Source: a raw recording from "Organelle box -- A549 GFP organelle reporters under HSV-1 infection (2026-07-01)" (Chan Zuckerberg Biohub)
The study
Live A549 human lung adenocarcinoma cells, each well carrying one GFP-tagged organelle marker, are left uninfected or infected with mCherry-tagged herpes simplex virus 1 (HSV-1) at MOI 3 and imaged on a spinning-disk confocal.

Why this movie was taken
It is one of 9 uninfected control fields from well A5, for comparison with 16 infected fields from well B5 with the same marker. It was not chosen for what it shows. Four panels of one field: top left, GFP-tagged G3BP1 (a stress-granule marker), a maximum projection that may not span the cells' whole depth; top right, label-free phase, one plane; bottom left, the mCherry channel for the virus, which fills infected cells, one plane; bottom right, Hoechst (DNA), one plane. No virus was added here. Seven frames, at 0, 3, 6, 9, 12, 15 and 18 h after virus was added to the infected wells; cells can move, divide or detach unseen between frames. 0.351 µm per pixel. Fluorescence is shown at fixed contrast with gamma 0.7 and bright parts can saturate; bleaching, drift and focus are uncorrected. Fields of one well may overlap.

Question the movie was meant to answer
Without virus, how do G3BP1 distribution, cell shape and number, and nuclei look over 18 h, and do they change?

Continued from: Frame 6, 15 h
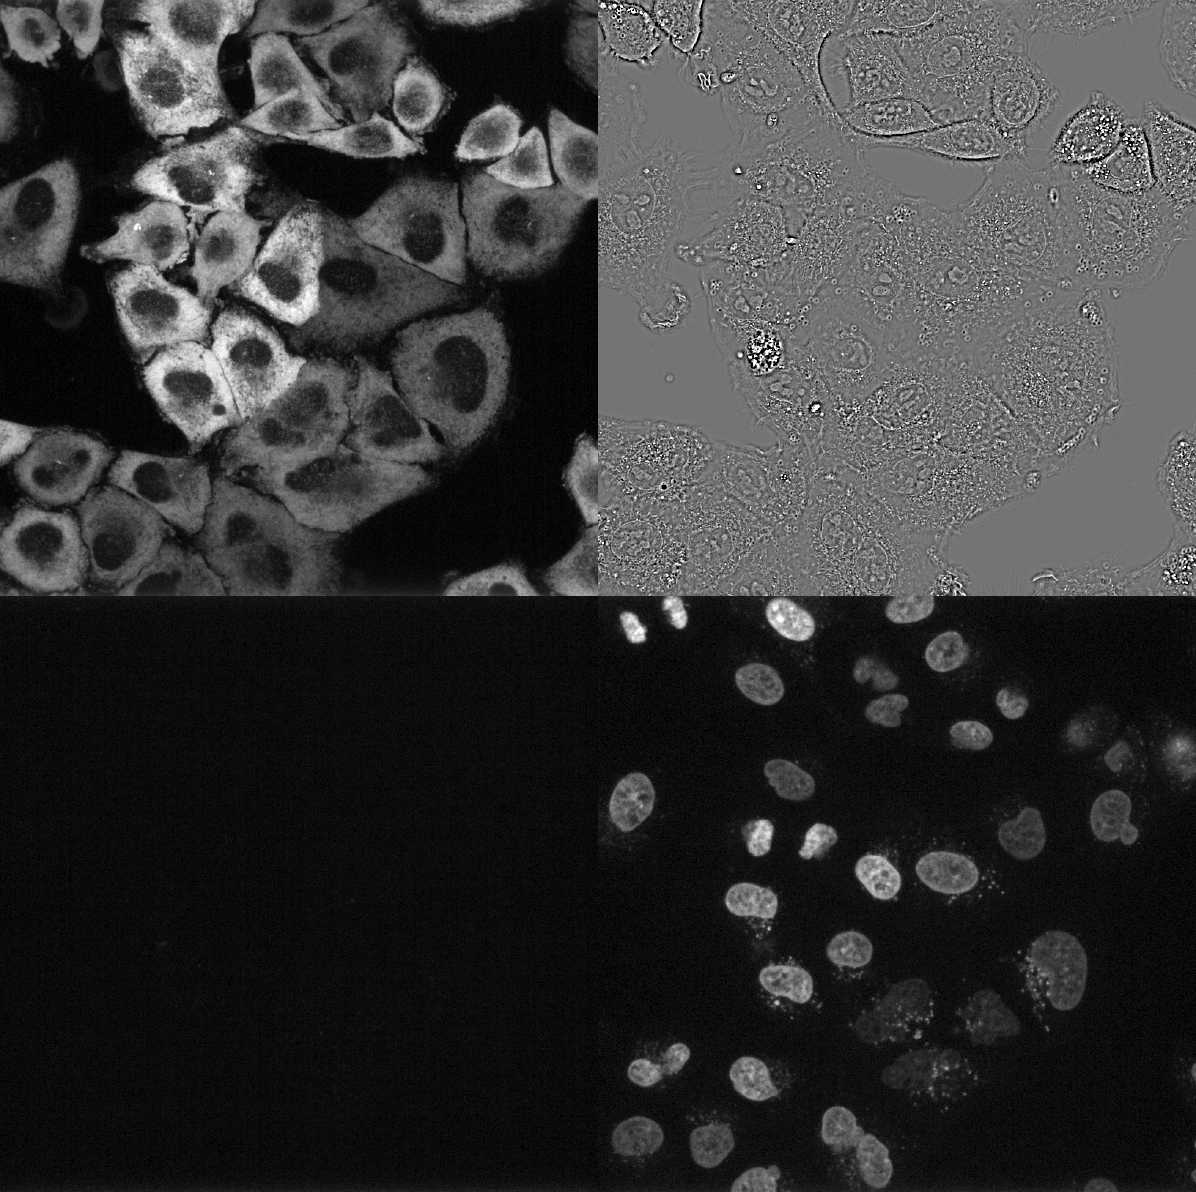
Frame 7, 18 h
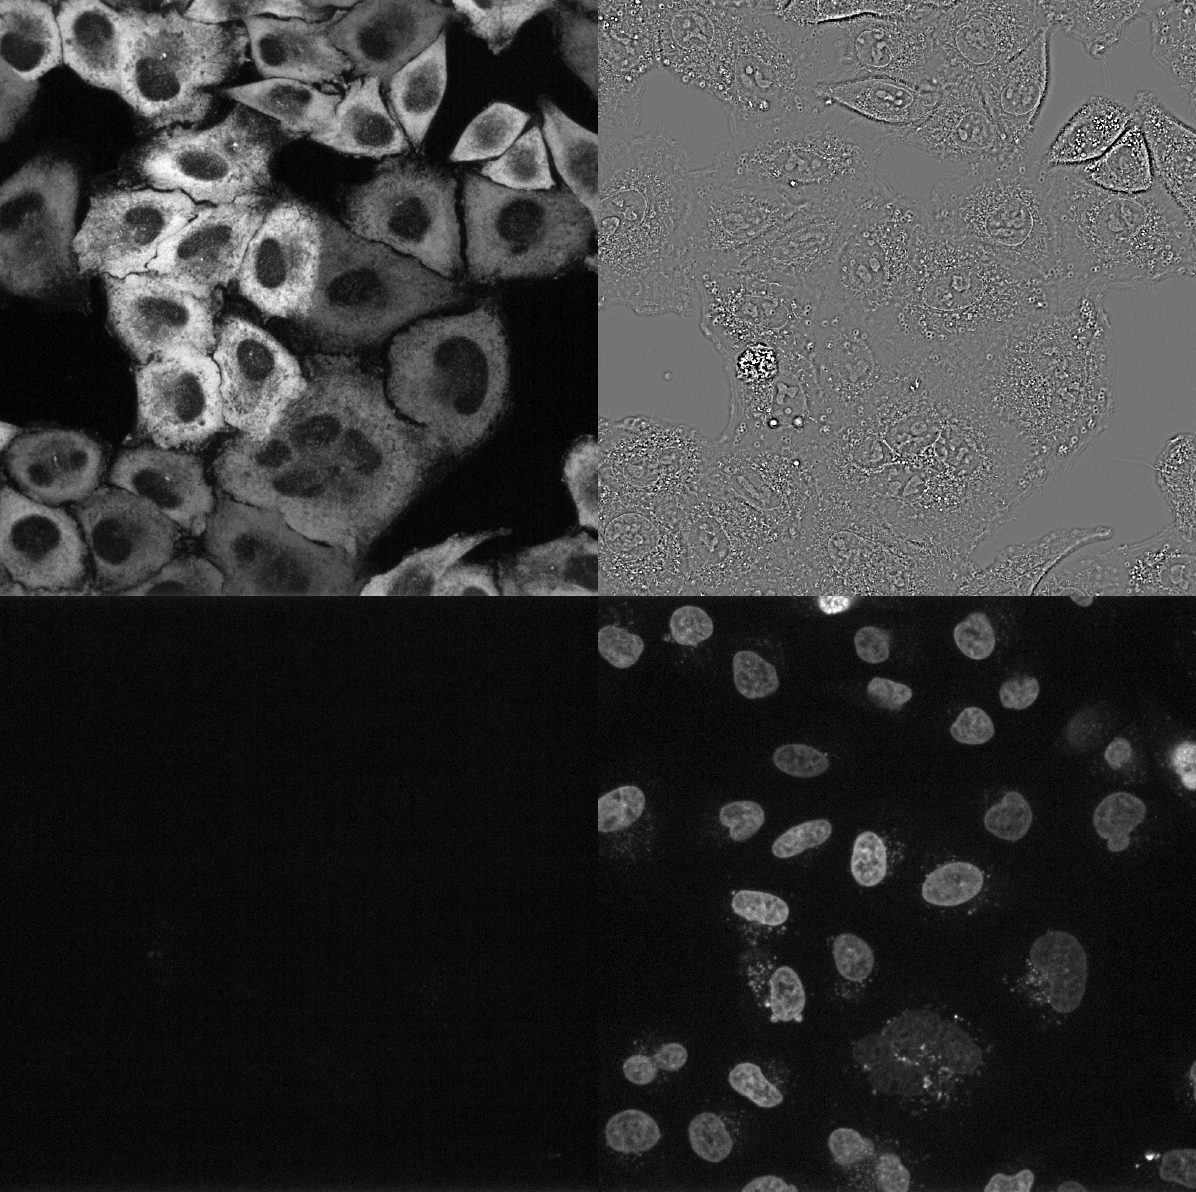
The giant cell's three-way division has apparently failed. The border that set one lobe apart at 15 h is gone, and one large cell with continuous G3BP1 now holds about four G3BP1-excluding nuclear areas around a shared centre, with the Hoechst specks pooled among them. Two lobes already shared cytoplasm at 15 h, so the furrows probably ingressed unequally and regressed before abscission. In other work, tripolar divisions often end in polyploid or multinucleate cells, through failed cytokinesis or rejoining of the daughters (PMC13325660, PMC4891019). Fusion of a separated lobe is therefore not excluded. The cell has gone from two nuclei to several, probably with raised ploidy.

Elsewhere division ended normally. The two small bright daughters in the left island and the upper-left pair have flattened and rejoined neighbours, and their nuclei have enlarged and dimmed as chromatin decondensed. The bright foci cluster in one island daughter has dwindled to faint specks, so it was not a lasting body. The lower-left cell still has two nuclear pieces.

Over 18 h without virus, cells multiplied and stayed motile, G3BP1 remained dispersed with only occasional foci, and mCherry stayed essentially empty.

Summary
G3BP1 is an RNA-binding protein that, in other work, condenses into stress granules when translation stalls and untranslated mRNA accumulates. In these uninfected A549 cells it stayed dispersed in the cytoplasm and mostly excluded from nuclei from 0 to 18 h. Through 6 h the cells mainly crawled, stretched and remade contacts, probably through actin-driven protrusion and junction turnover. By 9 h two cells had divided, and a third was apparently in prometaphase, its chromosomes condensed and G3BP1 entering the former nuclear space, as expected after envelope breakdown. Further divisions followed by 12 and 15 h. Daughters flattened, rebuilt nuclei that excluded G3BP1 and rejoined neighbours, so the open islands became larger, more continuous sheets. The giant binucleate cell rounded up at 12 h, had three lobes at 15 h of which only one was fully bordered, and was one multinucleate cell at 18 h, probably because its furrows regressed. No clear death was seen, though cells may detach between frames.

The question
Without virus, G3BP1 showed no field-wide granule assembly in any of the seven frames; only a few cells carried occasional juxtanuclear foci. Cells changed shape throughout. The field went from about 23 cells at 0 h to about 35 at 18 h, mainly after 6 h, and cell-covered area grew from just under half of the field to about two thirds by 15 h, with divisions contributing and movement across the field edges confounding the count. Nuclei stayed intact outside mitosis, varied in size and were often lobed. mCherry remained at background. Two other control fields from this well also stayed free of widespread granules and gained nuclei, whereas an infected field with the same marker shows a few cells full of bright G3BP1 granules, so such granules would be visible here. The movie answers clearly for gross G3BP1 distribution, and partly for number and nuclei: this is one field, the nuclei come from one plane, and three-hour gaps could hide brief granules. It cannot by itself show what infection changes.

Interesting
1. The giant cell's apparent three-way division was incomplete at 15 h and undone by 18 h, leaving about four nuclear areas. This could be tripolar mitosis with failed cytokinesis, raising ploidy. I am fairly confident of the outcome but less so of the mechanism; fusion or dye and light damage could contribute. Faster imaging with centrosome, tubulin and membrane markers would test it, alongside controls without Hoechst.

2. A few cells hold small juxtanuclear G3BP1 foci. One cell had a cluster at 12 h; after it divided, one daughter held a bright cluster at 15 h and only faint specks at 18 h. They could be small RNA condensates, tagged-protein aggregates or autofluorescent lysosomes. Identity is uncertain. Staining for poly(A) RNA, eIF3, TIA1 and LAMP1, cycloheximide treatment and untagged cells would separate these.

3. Lobed or satellite-bearing nuclei seem less common at 18 h than at 0 h, although the lower-left cell keeps two nuclear pieces. Spreading or division may round nuclei, but focal plane and cell turnover could explain it. Confidence is low; tracked 3D imaging with a lamin marker would test it.

